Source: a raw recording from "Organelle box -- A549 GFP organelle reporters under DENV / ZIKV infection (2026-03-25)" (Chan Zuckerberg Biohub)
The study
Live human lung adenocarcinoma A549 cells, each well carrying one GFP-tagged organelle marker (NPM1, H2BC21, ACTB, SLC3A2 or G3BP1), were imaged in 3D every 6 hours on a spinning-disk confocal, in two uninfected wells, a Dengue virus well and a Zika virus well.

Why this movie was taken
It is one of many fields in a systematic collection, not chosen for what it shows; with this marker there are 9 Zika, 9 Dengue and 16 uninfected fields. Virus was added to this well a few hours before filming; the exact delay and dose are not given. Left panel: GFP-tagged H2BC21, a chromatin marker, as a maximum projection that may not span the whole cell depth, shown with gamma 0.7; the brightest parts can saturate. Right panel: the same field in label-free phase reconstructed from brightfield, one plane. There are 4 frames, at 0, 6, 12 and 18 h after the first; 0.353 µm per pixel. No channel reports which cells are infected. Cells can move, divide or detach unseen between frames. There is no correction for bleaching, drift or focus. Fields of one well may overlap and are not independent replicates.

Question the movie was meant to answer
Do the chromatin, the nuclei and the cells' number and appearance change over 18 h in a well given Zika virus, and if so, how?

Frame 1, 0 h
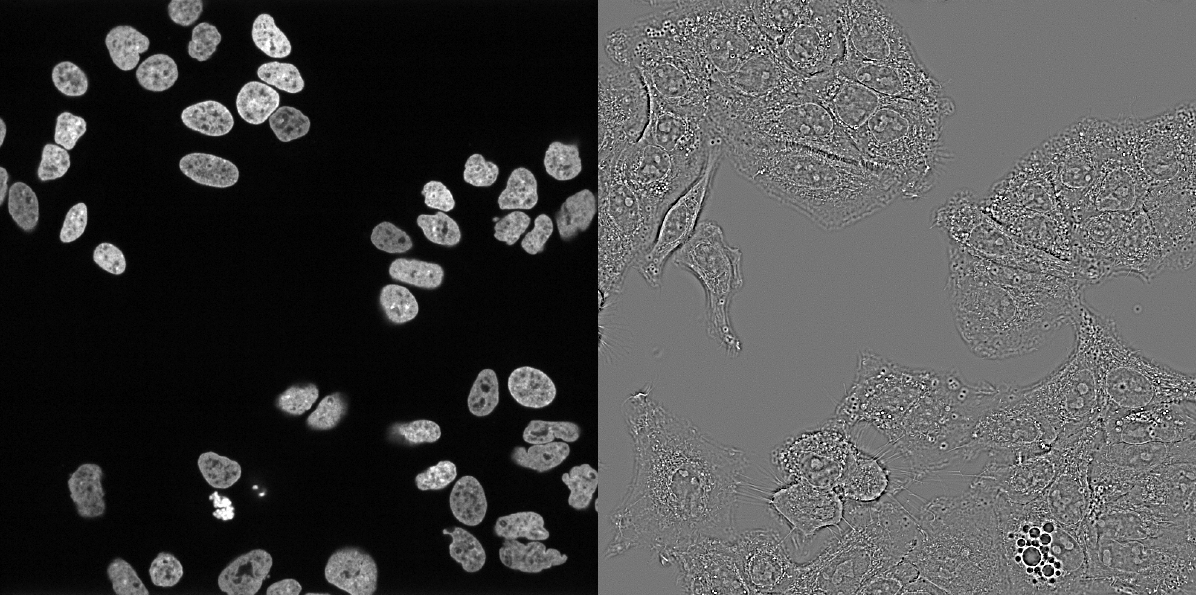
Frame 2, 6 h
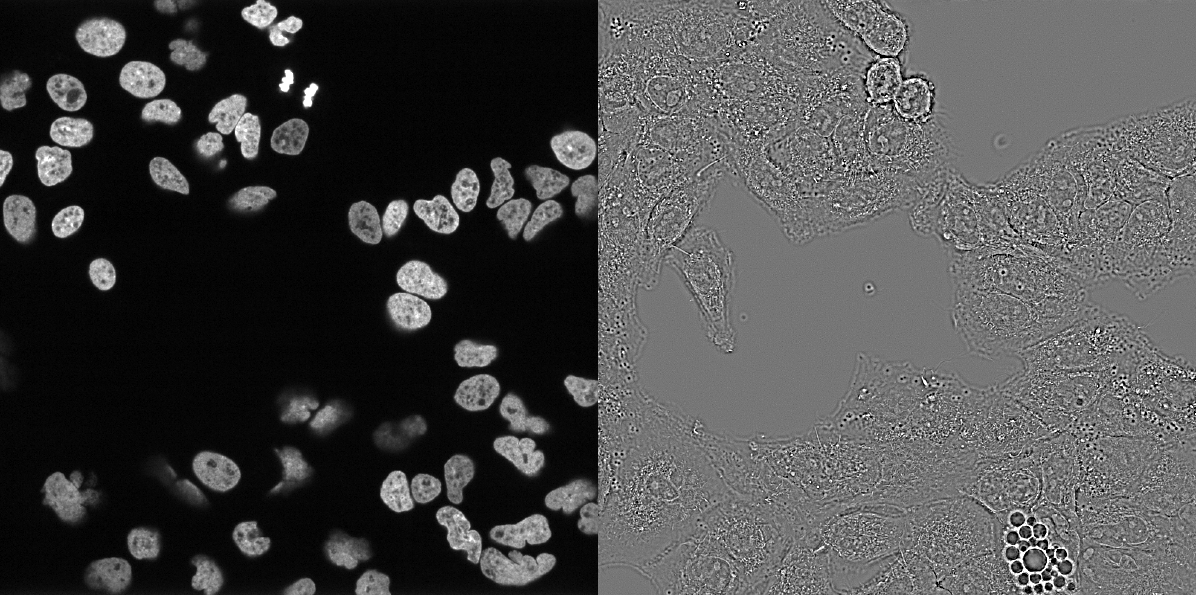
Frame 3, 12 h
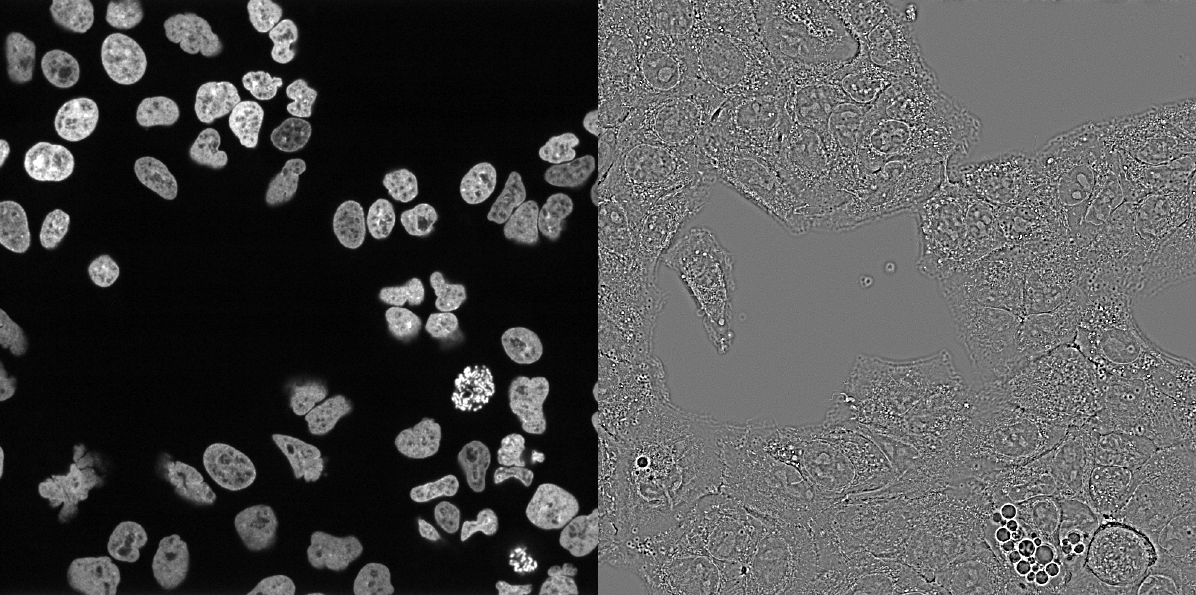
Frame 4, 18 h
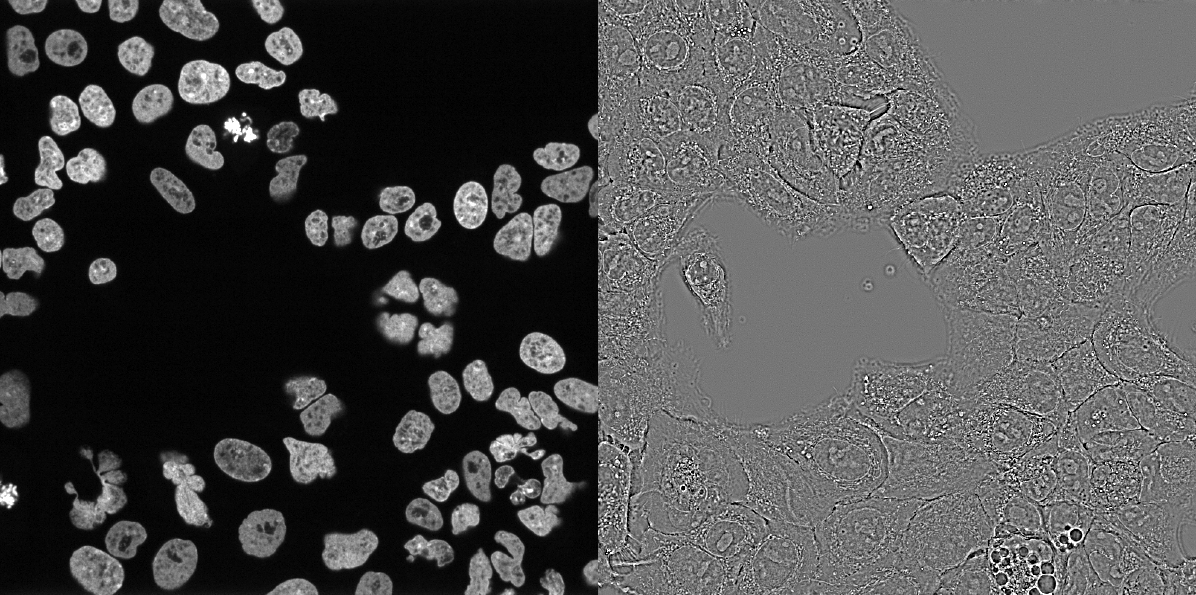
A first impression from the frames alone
One nucleus deforms stepwise into an open, finger-lobed C around a granular perinuclear mass. Frames: an only mildly irregular nucleus is budded at 6 h, deeply lobed at 12 h and an open C with thin chromatin bridges at 18 h. Its cell stays flat and shows no hypercondensed H2B. A round refractile body appears beside it at 12 h, and a granular patch fills the C at 18 h. Established: Zika remodels the ER and its replication sites gather beside the nucleus; lamina defects, centrosomal pulling and failed mitosis also produce lobed nuclei. Inference: progression over 12 h or more without apoptotic condensation suggests sustained mechanical indentation or loss of lamina stiffness, rather than death. A mitosis hidden between frames is not excluded.

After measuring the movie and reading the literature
A nucleus becomes lobed beside a granular patch
In a well given Zika virus, one cell's nucleus went over 18 hours from nearly oval to a many-fingered C around a granular patch; strongly lobed nuclei were scored in about 19 of 176 nuclei in three virus-well fields and 2 of 105 in three uninfected fields, but nothing shows which cells were infected or what deformed this nucleus.

The cause of this nucleus's shape cannot be tested here: there is no infection, ER, lamin or centrosome label, and frames are six hours apart. What follows separates what is seen from that.

One flat cell in the lower-left of a Zika-well field begins with an almost oval nucleus and ends, 18 h later, with an open C of several lobes, two tips hanging on thin chromatin threads. Solidity falls at every step, 0.95 to 0.87, 0.77 and 0.68, while projected area grows by about half. The 6 h frame is softer than the others, so its hazy buds are partly focus; the later lobes are sharp. The projection may cut depth, but is unlikely to create them.

The cell is not visibly dying: it stays flat and its chromatin does not condense. Total H2B-GFP rises about 1.9-fold, whereas three followed neighbours lost signal or peaked at about 1.45-fold. A completed division would have halved it. A mitosis that failed without cytokinesis would not, and could hide between frames.

As the concavity deepens, phase texture in it rises from 30 to 53 while the surrounding ring stays at 26-28. That contrast is flattered by smooth lamella in the ring: against other perinuclear cytoplasm the patch is at only the 41st, 59th and 86th percentile. This was measured in one cell, and granules were present at 0 h. The refractile body at 12 h lies at the nucleus's edge, with no demonstrated role.

Strong lobing is not a one-off. In condition-hidden 18 h tiles I scored about 19 of 176 nuclei in two Zika fields and one Dengue field, and 2 of 105 in three uninfected fields. By well this is 12 of 118, 7 of 58, 0 of 69 and 2 of 36, so one uninfected well is not far below the virus wells. With one well per virus, no well-level test is possible. Median solidity barely differs between conditions, one strictly lobed nucleus was already present in an uninfected field at 0 h, virus fields are denser, and blinding was partial. Uninfected2_4 also has lobed nuclei beside granular cytoplasm.

The literature supplies both candidate causes: a toroidal Zika compartment beside the nucleus, and mitotic errors with micronuclei in live H2B-labelled, Zika-infected progenitors, the nearest paper opened. Blebs also arise within 12 h after mitosis in uninfected fibroblasts. No passage found measures stepwise interphase lobing in flavivirus infection, but the search was limited.

The observation is confirmed in one cell. Indentation or lamina softening remains undecided against failed mitosis. Minutes-scale H2B filming followed by viral, lamin and centrosome staining of the same cells would decide.

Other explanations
1. Unseen failed mitosis or mitotic slippage, with the nucleus re-forming lobed and separating further; about 35%. For: 6 h gaps; bridges and near-detached tips; many mitoses in the field; fragmented nuclei in DENV_7; published Zika mitotic defects. Against: H2B never halves and shape worsens over three intervals, but failure without cytokinesis would not halve it, and blebs can appear within 12 h after mitosis in another cell type. Needed test: frames minutes apart; not available.
2. Ordinary A549 dysmorphy or crowding unrelated to virus; about 15% as sole cause. For: uninfected2_4 has a lobed cell with a central hollow at 0 h and a lobed, fragmented one at 18 h beside granular cytoplasm; virus fields are denser. Against: lower overall count in uninfected fields. Needed test: density-matched fields from more wells; not run.
3. Apoptosis: disfavoured (<5%). The cell stays flat and chromatin does not condense.
4. Focus, projection or overlapping nuclei: explains the 6 h blur; unlikely for one connected sharp object at 12 and 18 h.
The causes can coexist.

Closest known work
Nearest opened: PMC5180086: live H2B-mCherry in Zika-infected neural progenitors shows multipolar mitosis, laggards and micronuclei. Same: live H2B, Zika, abnormal nuclei. Differs: mitotic origin, other cell type. Left as new, if real: stepwise lobing of one nucleus without a seen mitosis, in A549, 1 cell.
PMC13517270 (opened): Zika replication compartment is a large toroid beside the nucleus, around the centrosome, with microtubules at its surface; NS3 alone makes a similar structure. Same: perinuclear mass. Differs: no nuclear-lobing measurement in the passages read.
PMC10754076 (opened): live imaging of flavivirus ER clusters converging near the nucleus (abstract). The words nuclei, indent, deform, kidney, concave gave no match.
PMC13288479 (opened): West Nile and Zika induce aggresomes in A549 and vesicles clustered on one side of the nucleus (abstract). The words nuclear shape, indent, deform, kidney, lobed gave no match.
PMC10766649 (opened): SUN2, nucleus-cytoskeleton link in flavivirus replication; matched passages concern ER and replication organelles.
PMC13761373 (opened): nuclear blebs form within about 12 h after mitosis, no virus, mouse fibroblasts.
Abstract only: PMC12611788, microtubule forces and nuclear damage in lamin-mutant heart cells; PMC2593798, juxtanuclear huntingtin aggregates distort the nuclear envelope.

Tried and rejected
Solidity alone was poor at separating conditions because touching nuclei also score low, and medians barely differ, so I used shuffled montages and rotated tiles. One control track ('upperdim') jumped to neighbouring objects, and 'up208' changed abruptly in area and may have divided; neither was used. The low-solidity montage missed lobed nuclei in uninfected2_4 at 18 h that the tiles caught, so its zero for uninfected 18 h is not relied on. The first phase-texture script failed and was rerun. The search limit was reached, so two planned searches, on the centrosome-centred compartment and on microtubule-driven lobing, were not done. Not run: concavity texture in other lobed nuclei, density-matched counts.

